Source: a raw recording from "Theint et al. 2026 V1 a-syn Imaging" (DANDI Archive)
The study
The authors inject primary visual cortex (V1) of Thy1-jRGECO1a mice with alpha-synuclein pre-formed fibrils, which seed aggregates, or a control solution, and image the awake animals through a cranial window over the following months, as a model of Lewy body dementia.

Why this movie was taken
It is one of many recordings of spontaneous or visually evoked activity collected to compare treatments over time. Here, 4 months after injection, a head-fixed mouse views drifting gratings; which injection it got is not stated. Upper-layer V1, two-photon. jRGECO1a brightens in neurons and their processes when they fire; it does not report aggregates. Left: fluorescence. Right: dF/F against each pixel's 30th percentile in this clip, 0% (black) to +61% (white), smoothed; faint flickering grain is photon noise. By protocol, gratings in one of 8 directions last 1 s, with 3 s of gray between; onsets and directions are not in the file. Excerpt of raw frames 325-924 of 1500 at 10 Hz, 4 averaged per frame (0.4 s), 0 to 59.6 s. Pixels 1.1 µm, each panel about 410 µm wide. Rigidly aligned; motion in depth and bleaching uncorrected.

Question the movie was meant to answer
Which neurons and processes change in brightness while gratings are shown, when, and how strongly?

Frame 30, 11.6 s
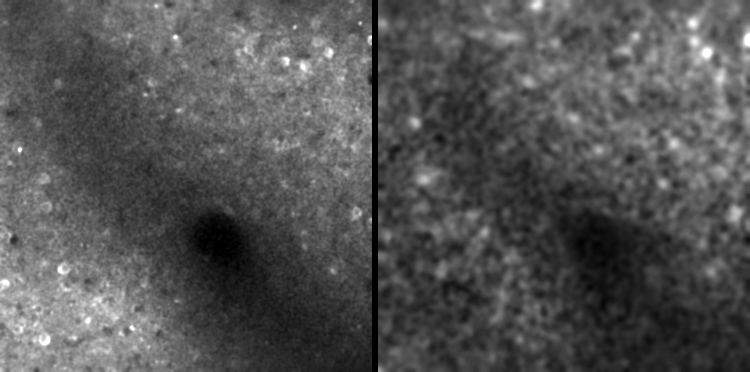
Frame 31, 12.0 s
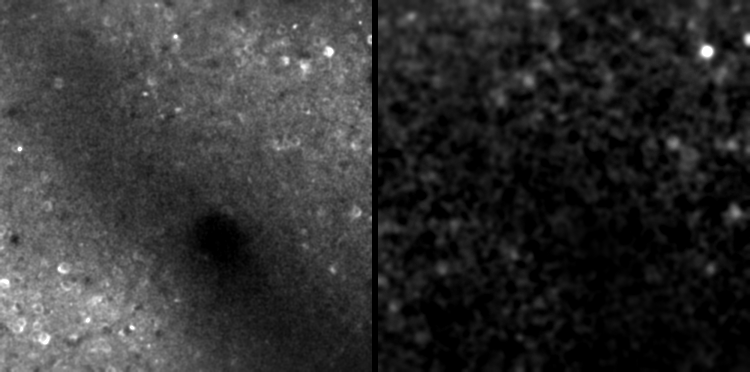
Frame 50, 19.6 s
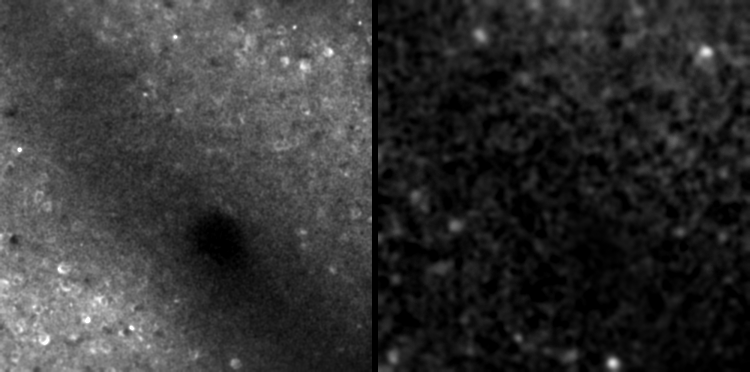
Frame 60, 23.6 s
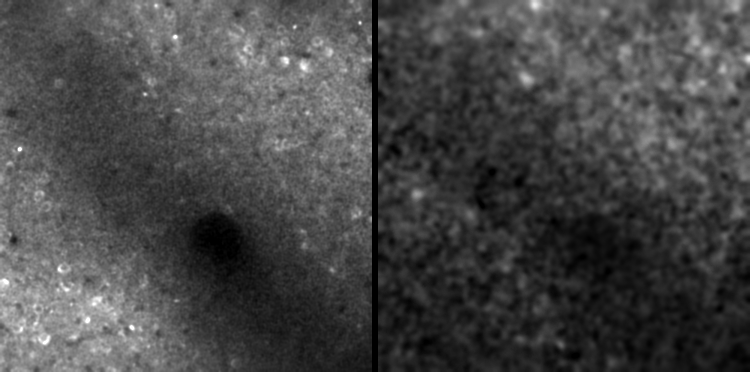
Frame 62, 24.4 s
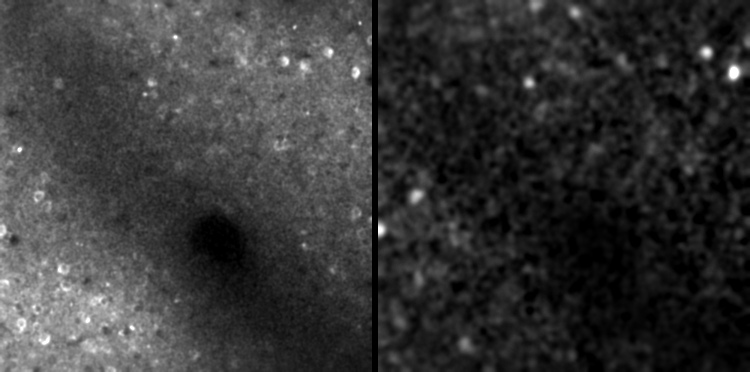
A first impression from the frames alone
Cluster-side neuropil repeatedly stays up or rises after the far side has gone quiet. Seen: at 4.8 s the cluster-side half, including part of the shadow, is clearly raised while the far half is near baseline. At 45.6 s a patch limited to the cluster side and the nearby field margin is raised while the far side is silent. Weaker versions appear at 1.6, 18.4 and 25.2 s, and the notes give another at 36.4 s. Several follow the far-side surge by about 0.8-2 s. The border is not fixed: at 4.8 s it crosses the shadow, and at 45.6 s it is more restricted. Inference: the two patches, about 200 µm apart, may receive differently timed input. Candidates are a delayed or offset response, different retinotopy, a spreading wave or local feedback. A tilt of the imaging plane could also produce a side-to-side gradient.

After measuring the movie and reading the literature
Brief one-sided cortical glows; only weak after-effect
In a mouse watching moving stripes, one side of the imaged visual cortex was clearly brighter after the other had gone quiet in 3 of 150 frames, and on average there was only a brief relative difference after each response, mostly because the other side dipped.

Tests the claim needs but the data cannot give: raw 10-Hz timing, grating onsets and directions, retinotopy, a z-stack and the full 150 s. The test that could be run, a cluster-side rise after the far-side surge, came out against a general rise.

What is seen: three strong cluster-side events in 150 frames, at 4.8, 16.8 and 45.6 s. At 4.8 s the lower-left neuropil is 15.9% up while the far side is near 1%, against a noise of 0.25%. Only that event passes a strict one-sided rule. The weaker listed events are small, and at 18.4 and 25.2 s the cluster side mainly fails to dip.

The far side surges once every 4 s; the cluster side responds at the same time and about a third as strongly. Whole-trace lag is zero within 0.05 s. At 1.2 s after the surge the cluster side exceeds mid-right in 12 of 14 cycles, but by more than 5% in only 4, and exceeds upper-right in 9 of 14, which is not significant. With matched patches the main movie gives p=0.056. The same tissue two months later repeats a relative excess, at 0.8 s, in 12 of 15 cycles (p=0.001). In neither session does the cluster side itself rise reliably (p=0.33, 0.60); the far side dips. So the repeated part is a regional difference in decay or undershoot, a weaker thing than a delayed cluster response.

One-sided frames occur in all five other movies, 5 to 19 frames each, most of all in this mouse before a black screen. Gratings are not needed for them. Patchy shared activity over an uneven evoked response is the simplest account. Its cause is untested.

Could processing produce it? The right panel's percentile baseline and scaling cannot, because I used left-panel intensities; the percentile sets where zero lies, so small negative values depend on it. Averaging four raw frames blurs timing: a 4-s cycle is sampled at ten fixed phases, so 0.8 v 1.2 s is not resolved, and a brief event may look simultaneous. Rigid alignment leaves depth motion; a small shift at 45.6 s is not excluded, while at 4.8 s structure brightens as expected. A 60-s excerpt gives only 14-15 cycles. Single-plane imaging mixes out-of-focus neuropil, so borders are blurred in depth.

Nearest paper opened is PMC5519560: shared neuropil, falling with distance, more heterogeneous in quiet wakefulness. The source paper could not be opened. Counts concern 2 sessions of one mouse for the post-surge difference and 6 movies for one-sided frames; treatment is unknown, so nothing bears on alpha-synuclein.

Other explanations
1) A genuine delayed or offset response on the cluster side in some trials (about 0.15). For: 4.8 and 16.8 s both fall 1.2 s after a surge; relative excess in two sessions. Against: own rise absent on average in both (p=0.33 and 0.60; p=0.71); the excess is at +1.2 s in one session and +0.8 s in the other; zero overall lag. Stimulus-direction test cannot be run.
2) Tilt or axial shift (about 0.07). For: lower-left template correlation at frame 13 is the clip's low (z -3.5; -2.2 after brightness correction); at frame 115 it falls in all five regions (z -1.0 to -2.4), so a small depth shift there is not excluded. Lower-left correlation is also related to the side difference (r=-0.39, upper-right r=0.30). Against: structural gain given brightness is ordinary at frames 13 and 115 (z -0.2 and -0.9 lower-left, 1.1 and -1.2 upper-right); lateral shifts do not track the imbalance (|r| at most 0.09). A z-stack test cannot be run.
3) Travelling wave (about 0.02). Against: no overall lag. Waves faster than 0.4 s per frame are untestable here.
4) Light leak or scan step (about 0.01). Against: fine structure brightens roughly with the region at frame 13 (0.144 v 0.113); borders at two angles. At frame 115 the slope, 0.063 v a regional 0.006, is not informative.
5) Processing: see full report.

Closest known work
Nearest: PMC5519560 (opened). Same: grating-evoked neuropil in mouse V1 layer 2/3, largely shared across the field, correlation falling with distance, more heterogeneous in quiet wakefulness. Differs: green dyes, 200-250 µm fields, no one-sided frames or post-response regional difference in the passages read. Left as new: only the single-frame patches with one side quiet, and the 0.8-1.2 s relative difference seen in the same tissue two months apart.
PMC11888233 (opened): V1 cells clustered by locomotion modulation; neuropil subtracted, no timing between patches.
PMC11136495 (opened): cortex-wide heterogeneity; neuropil subtracted.
PMC9376099 (abstract only): evoked waves at 3-6 and 30-50 Hz, too fast for this clip.
PMC4537103 (abstract only): rebound depolarisation, a lead for an offset response, untested here.

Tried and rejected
Corrected from the first version: opposite-side differences are fewer, not as common (far side >5% above cluster in 16 frames, cluster above far in 21; v mid-right 7 and 10). The same-mouse 6-month field can be matched (r=0.735, vessel and shadow visible in both); the dark 5-month field could not (0.367). Phase-shuffle p of 0.005 or less is driven mostly by the surge frames and is not used. Fixed sharp boundary: sigmoid R2 0.78 v plane 0.72, not claimed. Direction repeat every 8 cycles: autocorrelation 0.37 at lag 8 but 0.42 at lag 3, uninformative. In rec_16236173 a late quadrant excess (p=0.0018) comes from a faster fall elsewhere, its own value sagging 2.7%. In rec_16236142 the late excess is p=0.054.

